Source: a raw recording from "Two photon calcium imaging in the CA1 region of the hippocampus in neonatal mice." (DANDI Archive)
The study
The authors image hippocampal area CA1 by two-photon microscopy in awake, head-fixed mouse pups 5 to 12 days old, usually while recording spontaneous movements. They ask how the activity of pyramidal cells and inhibitory interneurons relates to the pup's own movements, and whether this changes with age.

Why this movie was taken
It is one of many recordings of spontaneous activity in that collection, not chosen for what it shows, so it may be uneventful. It shows the upper part of the CA1 pyramidal cell layer in a postnatal day 12 GAD-Cre pup. One grey panel shows GCaMP6s, virally expressed in pyramidal cells and interneurons; brightening reports a calcium rise. The tdTomato channel marking interneurons is not shown, so the two cell types cannot be told apart by label. The 168 frames, each an average of 3 raw frames, are about 0.36 s apart and cover 0 to 59.36 s. Pixels are nominally 1 µm (enlarged 2x). No stimulus was given. Movements were logged: a twitch at 1.9 s, startles at 7.8 and 23.0 s, complex movements at 40.9-48.3 s. The authors motion-corrected the data, but body movements can still shift the focal plane. Contrast is fixed, with slight smoothing and trimmed edges; the picture may be rotated or mirrored.

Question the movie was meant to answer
Which cells change in calcium signal, when, and is there any relation to the pup's movements?

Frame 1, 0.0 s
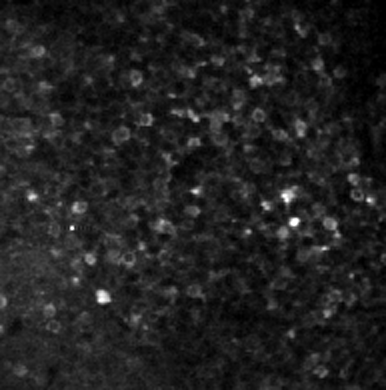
These are CA1 neurons in an awake pup at postnatal day 12: excitatory pyramidal cells packed into a layer, with scattered GABAergic interneurons that regulate when and how many of them fire. When a neuron fires, calcium enters through voltage-gated channels and binds GCaMP6s; the signal rises within a few hundred milliseconds and takes a second or more to decay, so brief firing should outlast several frames. In younger pups, CA1 bursts are known to follow twitches and startles, probably through sensory feedback from the moving limbs. Around the end of the second week, growing perisomatic inhibition is thought to loosen that link, and this recording samples that transition.

At this moment, before the first logged twitch, most labelled cells sit at low calcium. Many somata appear as dim rings because GCaMP stays in the cytoplasm and out of the nucleus. A few compact cells are much brighter, including a tight group in the close-up and one isolated soma far from it. They may be active, but strong expression, or a sensor-filled nucleus in an unhealthy cell, would look the same; only a change over time can tell. Interneurons cannot be picked out by brightness or shape here.

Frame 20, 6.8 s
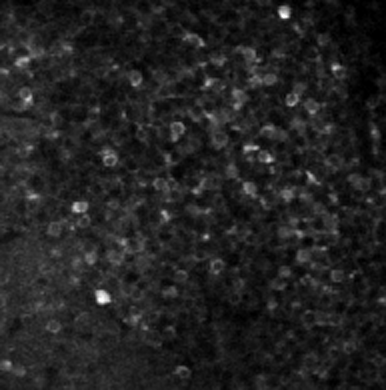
The CA1 neurons fire strongly only in scattered cells, each with its own calcium transient, on top of a weak rise and fall shared across the layer. The tight group that was bright at the start fades over about 3 s, so those cells were probably finishing a burst rather than simply expressing more sensor. One soma brightens between 1.1 and 2.1 s. Two others, one in the close-up and one far off at the field's edge, appear between 2.1 and 3.6 s; the first decays by 6.8 s, while the other stays bright, suggesting longer or repeated firing. The diffuse signal from dim somata and neuropil crests near 2.5 s, falls about 15% by 5.0 s, then climbs again from about 5.3 s. Ring-shaped somata light up with this second rise, well before the logged startle.

The 1.9 s twitch recruits no clear population burst: the shared signal was already high at 0 s and gains only about 5% by its crest, and strong onsets nearby are staggered. The isolated bright soma is otherwise steady but flashes brighter for one frame at 2.1 s. That is too brief for a GCaMP6s transient, so the twitch probably jolted the tissue.

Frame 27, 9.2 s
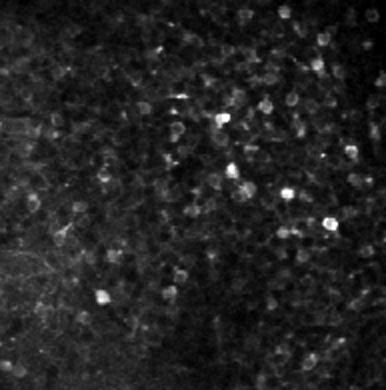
CA1 reaches a broad crest of weak activity just as the 7.8 s startle occurs, then switches to strong firing in a smaller set of cells. The shared signal from dim ring-shaped somata and neuropil rises about 20% from its low at 5.0 s to a crest near 7.8 s, so it starts over 2 s before the startle and cannot be feedback from it. The brightest pair of adjoining somata also precedes the startle: they start to rise at 7.1 s, are very bright by 7.5 s and stay high to 9.2 s, suggesting sustained or repeated firing. One ring-shaped soma near them is up by 8.5 s. Three more begin around 8.9 s and are much brighter at 9.2 s, when others toward the field's edge join.

This late group starts roughly a second after the startle, slow for direct sensory feedback, which in younger rats reaches the hippocampus in about 0.2 s [PMC10217913]. Delayed recruitment through a network already excited by the broad rise, or chance overlap, are both possible. The isolated soma flashes brighter at 7.8-8.2 s and thin neurites appear at 9.2 s, so the tissue moved slightly, but many somata hold their place and the strong cells brighten over successive frames, as calcium would.

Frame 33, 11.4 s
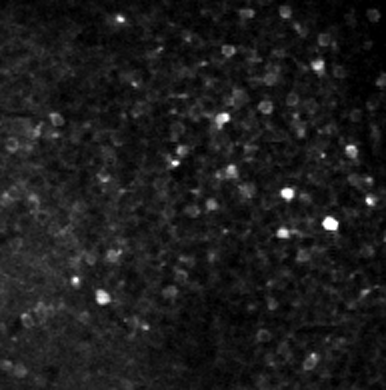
CA1's shared weak activity dies away while the set of strongly active cells, far from dispersing, grows and then persists. Dim rings and neuropil lose about 17% of their signal from 9.2 to 11.4 s, yet strongly bright cells rise from about eight to about twelve by 10.0 s, and most are still bright at 11.4 s. This suggests that a brief shared excitation has left a selected group firing, or at least clearing calcium slowly. A soma with a short process and the faint neurites fade; this could be calcium decay or a small return of the focal plane.

Other cells join one by one: a soma in the close-up and a neighbouring pair at about 9.6 s, a ring-shaped soma at 10.0 s, others at 10.3-10.7 s, one near the edge at 11.0 s and a distant one at 11.4 s. The first of these follow the startle within 2-3 s and could belong to the same response; no new movement is logged.

The strongest cell shows a dark nucleus at 9.2 s but looks solid from 9.6 s because its signal exceeds the display range. It stays above that ceiling to 11.4 s, suggesting continued firing, and its nucleus cannot be judged. The isolated soma remains steady, making high baseline sensor more likely than a single burst.

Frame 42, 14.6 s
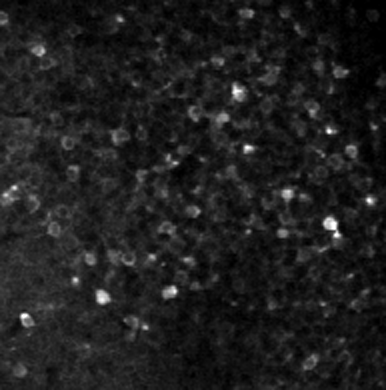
CA1 keeps passing activity from cell to cell with no logged movement, and by 14.2-14.6 s more somata are active together. One soma in the close-up is bright by 12.1 s and stays high to 14.6 s, suggesting repeated firing. Others follow singly: a distant soma at 12.8 s, a ring-shaped neighbour and a cell near the edge by 13.5 s, and two more by 14.2 s, one compact and in the close-up, the other far away. Several dim rings then appear across the layer by 14.6 s.

This spread of onsets argues against one synchronous burst. A small focal shift could reveal some rings, but long-lasting bright cells hold their positions, so it probably does not explain the large single-cell rises. CA1 evidently needs no movement to recruit cells. Strong onsets are sparser here than in the second or so after the startle, however, so this activity does not rule out a response to it.

The strongest cell stays at its ceiling until about 13 s and then starts to dim, while a small soma or process touching it brightens from 12.1 s. Other earlier cells decay over 1-3 s.

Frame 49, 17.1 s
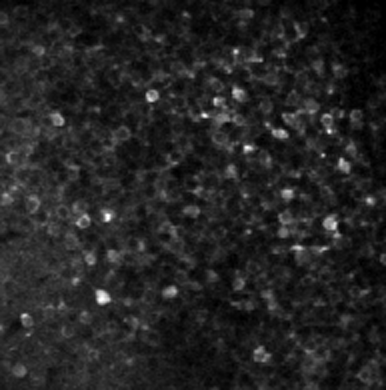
CA1 enters a second clear spell of broad, weak recruitment, this time with no logged movement. The signal shared by dim ring-shaped somata and neuropil is low at 15.6 s and about 17% higher by 17.1 s, a rise of the same kind as the one that led into the first startle. CA1 at postnatal days 10-12 is known to alternate between silence and bursting every 2-10 s or so, even in pups at rest [PMC9762703], and this spell fits that rhythm.

Strong responses stay cell-specific within it. One soma in the close-up jumps at 14.9 s and fades over the next 2 s, as expected from a brief burst followed by calcium clearance. A nearby soma climbs slowly from 15.3 to 17.1 s, more consistent with continuing spikes. Between 15.6 and 16.4 s, an elongated soma in the close-up and several cells far apart across the layer brighten strongly; two more ring-shaped somata follow by 16.7-17.1 s. This scatter argues against a wave spreading between neighbours.

A small movement may contribute to the streak-like processes at 17.1 s, but the steady isolated soma argues against a large one. The strongest cell dims clearly, suggesting its long firing episode is easing.

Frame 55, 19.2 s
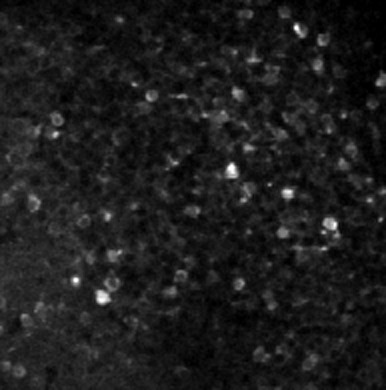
The CA1 neurons active in the denser spell are now falling quiet while a different set takes over, still without logged movement. The elongated soma in the close-up and the ring-shaped cell near it fade over 1-2 s, consistent with calcium clearance after firing, and the faint rings across the layer dim too. In the opposite direction, one close-up soma that was dim at 17.1 s climbs at 18.1 s, is very bright by 18.5 s and remains so, probably a strong burst or sustained spiking.

Several somata near one corner and edge of the field emerge between 17.8 and 18.5 s, one of them peaking later, by 18.8 s. This local grouping could be shared input, but line-like distortions around 18.1 s suggest slight tissue motion may have brought some into focus. Far away, a compact cell brightens by 18.8 s and a ring-shaped soma beside the isolated bright one by 19.2 s, while that bright soma barely changes. Activity in one cell without its neighbour following argues for selective firing.

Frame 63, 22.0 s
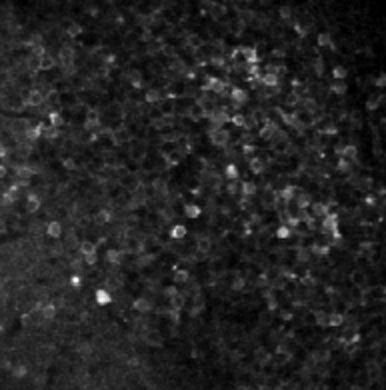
CA1 first quietens, then recruits many cells weakly at once, in a spell as broad as those that crested near 7.8 and 17 s. From 19.2 to 20.3 s few new cells fire and most earlier ones fade, including the ring-shaped soma beside the isolated bright cell. The brightest close-up soma dims gradually but stays visible, consistent with slow clearance or weaker continued firing. At 20.6 s two separate close-up somata jump within one or two frames, probably each with its own burst.

From about 20.6 s the shared signal climbs, and by 22.0 s it is more than 20% above its low. Dim rings appear across the layer, denser in two patches, while one soma just outside the patches brightens sharply. This looks like shared network drive, although still partial. It begins about 2 s before the 23.0 s startle, so that startle's sensory feedback cannot cause it; activity leading up to the movement, a common drive to both, or chance timing could. The first startle also arrived on a broad spell already under way, while the 17 s spell passed with no logged movement. A small unlogged movement could reveal some rings, but persistent somata hold their places and the isolated soma stays steady.

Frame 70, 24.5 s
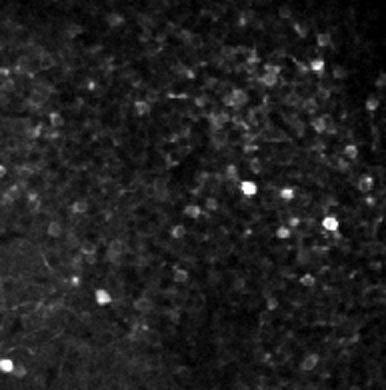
CA1 switches from broad, weak activation to strong firing in a few cells shortly after the 23.0 s startle. The shared signal crests at 22.7 s, just before the startle, and the dim rings thin out over about 2-3 s, especially in the two patches, consistent with calcium clearance as the drive wanes.

Against this fading background, one close-up soma and one near a far corner jump at 23.8 s and are very bright by 24.2 s. A soma within one patch rises at 24.2 s and peaks by 24.5 s, when two more join. Their large, rapid rises suggest bursts. The isolated soma flashes brighter for one frame at 23.1 s, so the startle jolted the tissue briefly. But the strong cells rise later and stay bright, and the corner cell's dim neighbour barely changes, so a focal shift is unlikely to explain them.

These onsets lag the startle by roughly 0.8-1.5 s, resembling the delayed cluster after the first startle. That strengthens the case for a link to movement. Both startles, however, fell on the crest of a broad spell that had begun about 2 s earlier. The strong firing could therefore be the late phase of that spell rather than a response, and two events cannot separate these.

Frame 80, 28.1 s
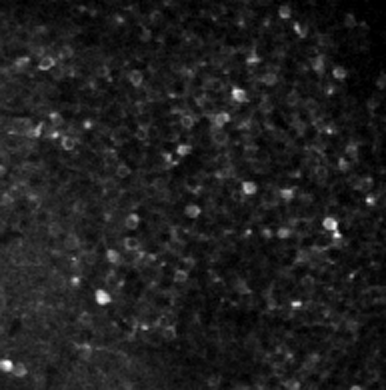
CA1 returns to staggered, cell-by-cell recruitment after the startle, while the cells that fired strongly then wind down. The patch soma that peaked at 24.5 s loses most of its signal by about 27 s. The brightest close-up soma fades more gradually and is still visible at 28.1 s, and the corner cell dims only a little. This slower decline suggests larger bursts or some continued firing.

New onsets come without logged movement. At 25.2 s, two adjoining somata beside the brightest close-up cell brighten and fade within about a second, while a soma farther along the layer begins a longer rise, peaking near 26.3 s. Another, near the isolated bright cell, also appears at 25.2 s. From 27.0 s a different close-up soma climbs, and a small body touching a long-active cell brightens.

By 28.1 s several well-spaced ring-shaped somata join, hinting at renewed partial drive. Sharper rings and new processes could also reflect a slight focal shift, but long-bright somata hold their places. This continuing turnover keeps the startle link tentative.

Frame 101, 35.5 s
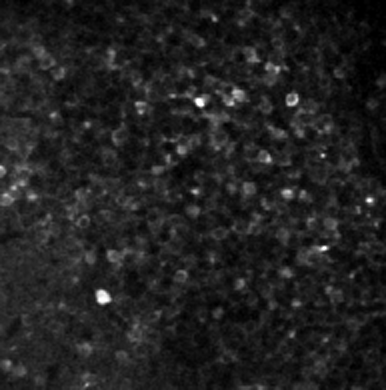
CA1 goes through a full cycle of broad, weak recruitment, relative quiet and renewed recruitment with no logged movement. The partial drive hinted at earlier peaks near 29.1 s, when rings appear across much of the layer. They thin out by about 33 s and spread again by 35.5 s, over 5 s before the next logged movement. This makes the broad activation before the second startle look less like a movement precursor and more like an ongoing network fluctuation. Largely different cells light up at successive crests, which a simple focal shift to another plane would not predict. The isolated soma does flash brighter around 30.0 and at 35.5 s, as it did at the startles, so brief unlogged movements are possible.

Individual neurons keep their own timing. One close-up soma jumps by 29.1 s and fades over about 3 s. During the lull, another becomes very bright by 32.0 s and declines slowly, while a long-visible soma brightens again, so quiet applies to the population, not every cell. An elongated soma fires twice, near 29 and 33 s. By 35.5 s two further somata are bright, one having begun by 34.1 s. The corner cell active after the startle has lost only about half its rise by 32.0 s and most of it by 35.5 s.

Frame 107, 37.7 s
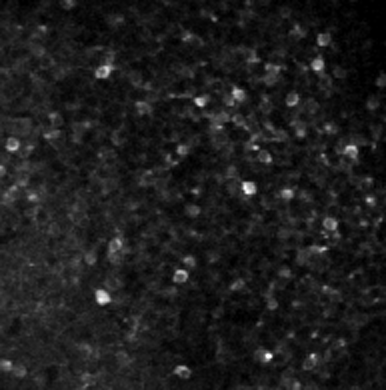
CA1 shifts from broad, weak activation to strong firing in about ten scattered cells, with no logged movement. The dim rings thin out, including those in the small group at the field's edge, while well-separated somata rise in turn. One near a far corner begins at 36.3 s. By 36.6-37.0 s, two close-up somata, one at the close-up's border and several distant cells have brightened. Three more, far from one another, climb by 37.3-37.7 s. The strongest close-up cell was faintly visible beforehand and peaks within about 0.7 s, suggesting a burst.

The same sequence, weak recruitment followed by strong firing in a few cells, surrounded the 23.0 s startle. Its return here, over 3 s before the next logged movement, weakens the startle explanation and favours internally generated network fluctuations, though an unlogged movement is possible. Streaks near 36.6-37.0 s suggest slight tissue motion, but long-bright cells hold their places. One earlier ring-shaped soma fades slowly, consistent with calcium clearance.

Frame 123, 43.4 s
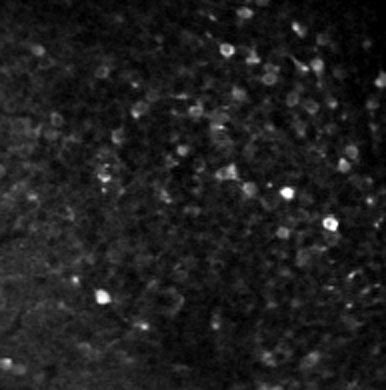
CA1 winds down its last bout, enters a new spell of broad, weak recruitment just before the longer movement, and then fires strongly in a new set of cells. From 37.7 to 39.5 s the brightest close-up soma and several distant cells dim gradually, consistent with calcium clearance, while single cells still fire: one soma rises by 38.7 s and another, far from it, by 39.5 s.

The shared signal starts to climb at about 39.8 s, a second before the logged onset at 40.9 s, and crests about 16% higher near 41.2 s. Many somata begin together around 40.5 s, including a ring-shaped close-up soma and a distant one, and a close-up neighbour follows by 41.6 s. The largest rises come during movement: one close-up soma jumps by 42.3 s, a second is very bright by 43.4 s, and others appear beyond the close-up. Both were visible earlier and brighten in place, suggesting bursts.

This clustering fits movement-related drive, but the same sequence of weak recruitment then strong firing occurred without it. The isolated soma flashes at 40.9 s, dims by about 15% at 42.7 s and brightens again by 43.4 s. Together with sliced-looking somata, this shows repeated focal jumps, so newly visible cells are weaker evidence.

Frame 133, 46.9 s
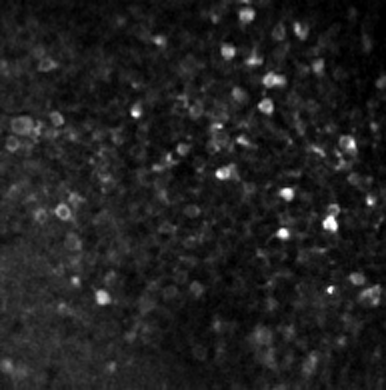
CA1 keeps recruiting cells throughout the ongoing movement, in staggered steps rather than one synchronous burst, so movement appears to accompany a sustained active state. In the close-up, one soma of an adjoining pair brightens by 44.1 s and stays high, suggesting repeated firing. Two neighbouring somata peak near 44.4 s and a triangular one near 45.1 s; all three then dim. Just beyond the close-up, a dim soma climbs by 45.9 s and is very bright by 46.9 s, the clearest gradual rise in place.

A second group joins between 46.2 and 46.9 s: two touching somata, another nearby, and ring-shaped cells far across the layer, while the diffuse signal rises by about 10% from its low at 44.8 s. Shared drive from sensory feedback or the local network could explain this.

Focal shifts are large here and set the limits of the reading. Around 44.1-45.1 s structures not seen before appear across the field, and another abrupt change comes near 46.2 s. The isolated soma is clearly brighter than usual from 43.7 to 45.9 s, then loses about 30% by 46.9 s. Cells that appear only at these jumps may have moved into focus. Similar bouts at rest still prevent a firm link to movement.

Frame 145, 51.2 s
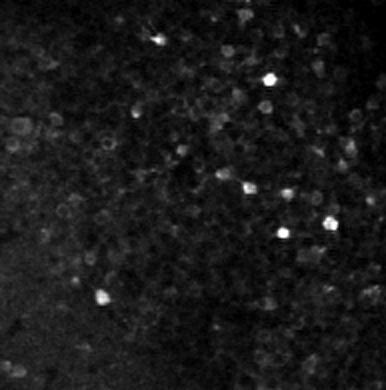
CA1 winds down as the logged movement ends at 48.3 s, leaving a sparse set of strongly active cells rather than falling silent. The shared signal crests near 47 s, while the pup is still moving, and drops by about 16% to 51.2 s, its lowest level so far. Many ring-shaped somata dim with it, including the bright ring far across the layer, consistent with calcium clearance as shared drive wanes. Similar lulls occurred at rest, so stopping movement need not be the cause.

The largest response begins before movement stops: one soma of a touching pair jumps by 47.6 s and remains very bright to 51.2 s, probably from a strong burst followed by further spikes, while its partner fades. The cell that climbed just beyond the close-up also stays high, dimming slightly only by 51.2 s. After movement, a close-up soma rises steadily from 49.1 to 51.2 s and a distant one brightens by 51.2 s, so recruitment continues without logged movement.

The isolated soma brightens past its usual level at 48.0 s and settles back to it from 48.3 s, exactly as movement stops. This supports focal shifts, not firing, as the reason for its swings during the movement.

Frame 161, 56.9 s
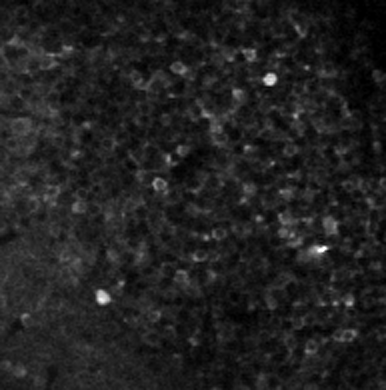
CA1 completes its wind-down with no logged movement, reaching the quietest point so far near 52.6 s, then slowly enters another spell of broad, weak recruitment. Most of the brightest cells left from the movement lose signal gradually over 4-5 s, as does a distant soma over about 3 s. This suggests that their firing tapers off while calcium is cleared, rather than stopping abruptly. The strong soma of the touching pair is the exception: it dims to 54.0 s, brightens again in place by 54.7 s and fades once more by 56.9 s, probably a second burst.

The main new response is a compact, elongated cell or process against a larger, dim soma. It is strongly bright by 54.0 s, peaks near 55.1 s and persists, suggesting a burst with continued firing. Two distant somata also appear by 54.0 s.

By 55.8 s ring-shaped somata light up, including one beside a fading close-up cell. By 56.9 s rings spread across the layer and the shared signal is about 20% above its low, as in earlier bouts at rest, again favouring internal network drive. Streaks then indicate tissue motion, so focal shift may add rings, although the isolated soma holds steady.

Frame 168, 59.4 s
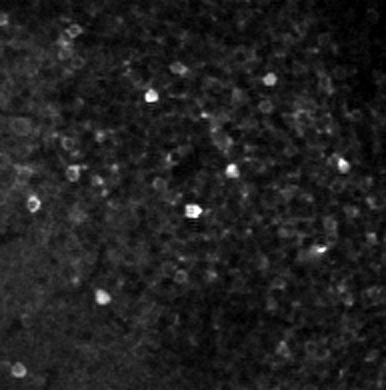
CA1 again adds strong firing in a few scattered neurons to a broad, weak recruitment, more than 8 s after the last logged movement. The shared signal crests near 57.3 s but barely falls: dim rings are still spread across the layer at 58-59 s, so here the strong firing builds on the weak spell rather than replacing it. One soma, only a faint ring at 57.6 s, is very bright by 58.3 s and stays high. A second jumps from dim to very bright between 58.6 and 59.0 s, and a third at the close-up's edge climbs from 58.6 s. Well-separated cells follow at 59.0-59.4 s, including a ring-shaped soma and one in a far corner. These fast rises suggest staggered bursts; slight tissue motion may alter faint rings, but the isolated soma holds steady. The compact elongated cell dims only slightly.

This resembles the bout near 37 s and again favours internal network drive, perhaps briefly permissive excitation that pushes a few cells to burst. Across the movie, strong firing sometimes accompanied movement but also arose without it. No firm link emerges from this minute, and pyramidal cells and interneurons cannot be separated.

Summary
CA1 pyramidal cells and the interneurons that restrain them cycle between quiet and broad, weak recruitment, while strong firing passes among small, changing sets of cells. Firing lets calcium in, and GCaMP6s reports it with a fast rise and a decay of a second or more. The signal shared by dim somata and neuropil crests near 2.5, 7.8, 17, 22.7, 29, 35.5, 41, 47 and 57 s, mostly 5-10 s apart; several crests stand some 15-25% above the preceding low. Different cells join at each crest, nearly as chance would predict. Strong firing in scattered cells often follows, most clearly at 9-10, 24, 36.5-37.5, 42-44 and 58-59 s. During complex movements (40.9-48.3 s) recruitment was sustained and staggered, then fell to the quietest point near 52.6 s. No synchronous burst involved most labelled cells. Other work describes this regime at postnatal days 10-12: bursts every 2-10 s or so that recruit cells almost at random [PMC9762703]. Internal network drive, limited by inhibition, probably explains it here, though inhibition was not measured.

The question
Partly answered. Which cells change, and when, is fairly clear: many scattered somata brighten singly or in loose groups, and the active set differs between 0, 14.6, 24.5, 43.4 and 59.4 s. The relation to movement is suggestive but not settled. Both startles and the start of the complex movements fall within about 0.3 s of a crest, and the twitch about 0.6 s before a shallow one. The larger rises begin 1-2 s or more before the logged movement, so sensory feedback from it cannot start them. About 16 and 9 strong onsets come 0.3-1.8 s after the two startles. That is about three times the number expected at shifted times, and more than the 1-6 after four crests without logged movement. Yet crests at 17, 29, 35.5 and 57 s had no logged movement, two startles are few, and movement jolts the tissue. Age effects and cell types cannot be assessed.

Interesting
1. Broad, weak recruitment repeats every several seconds, and a few scattered neurons then fire strongly. The shared rise may be a brief network excitation that pushes the most excitable cells to burst, and movement may share its cause. Confidence is fairly good that the cycles are real, because different cells light up each time, and low for the mechanism, because neuropil and focus contribute. Per-cell traces with neuropil correction, the full recording's movement log and simultaneous field-potential recording would test it.

2. Neighbouring somata fire independently. In the corner pair, one cell is very bright at 24.5 s while its partner stays dim; the partner brightens only at 59.4 s, when the first has faded. This suggests cell-specific input or inhibition. Confidence is fairly high for this pair, low as a rule. Pairwise correlation against distance would test it.

3. The isolated soma stays bright and filled. It flashes briefly within about 0.4 s of every logged movement onset (1.9, 7.8, 23.0 and 40.9 s) and swings up and down through the complex movements, so those changes probably report tissue jolts rather than firing. Similar flashes near 30.0 and 35.5 s may mark unlogged movements. Its steady brightness could mean an overexpressing or unhealthy cell, or a tonically firing neuron, perhaps an interneuron. Confidence in any one explanation is low. The tdTomato channel, a nuclear stain and targeted electrical recording would distinguish them.

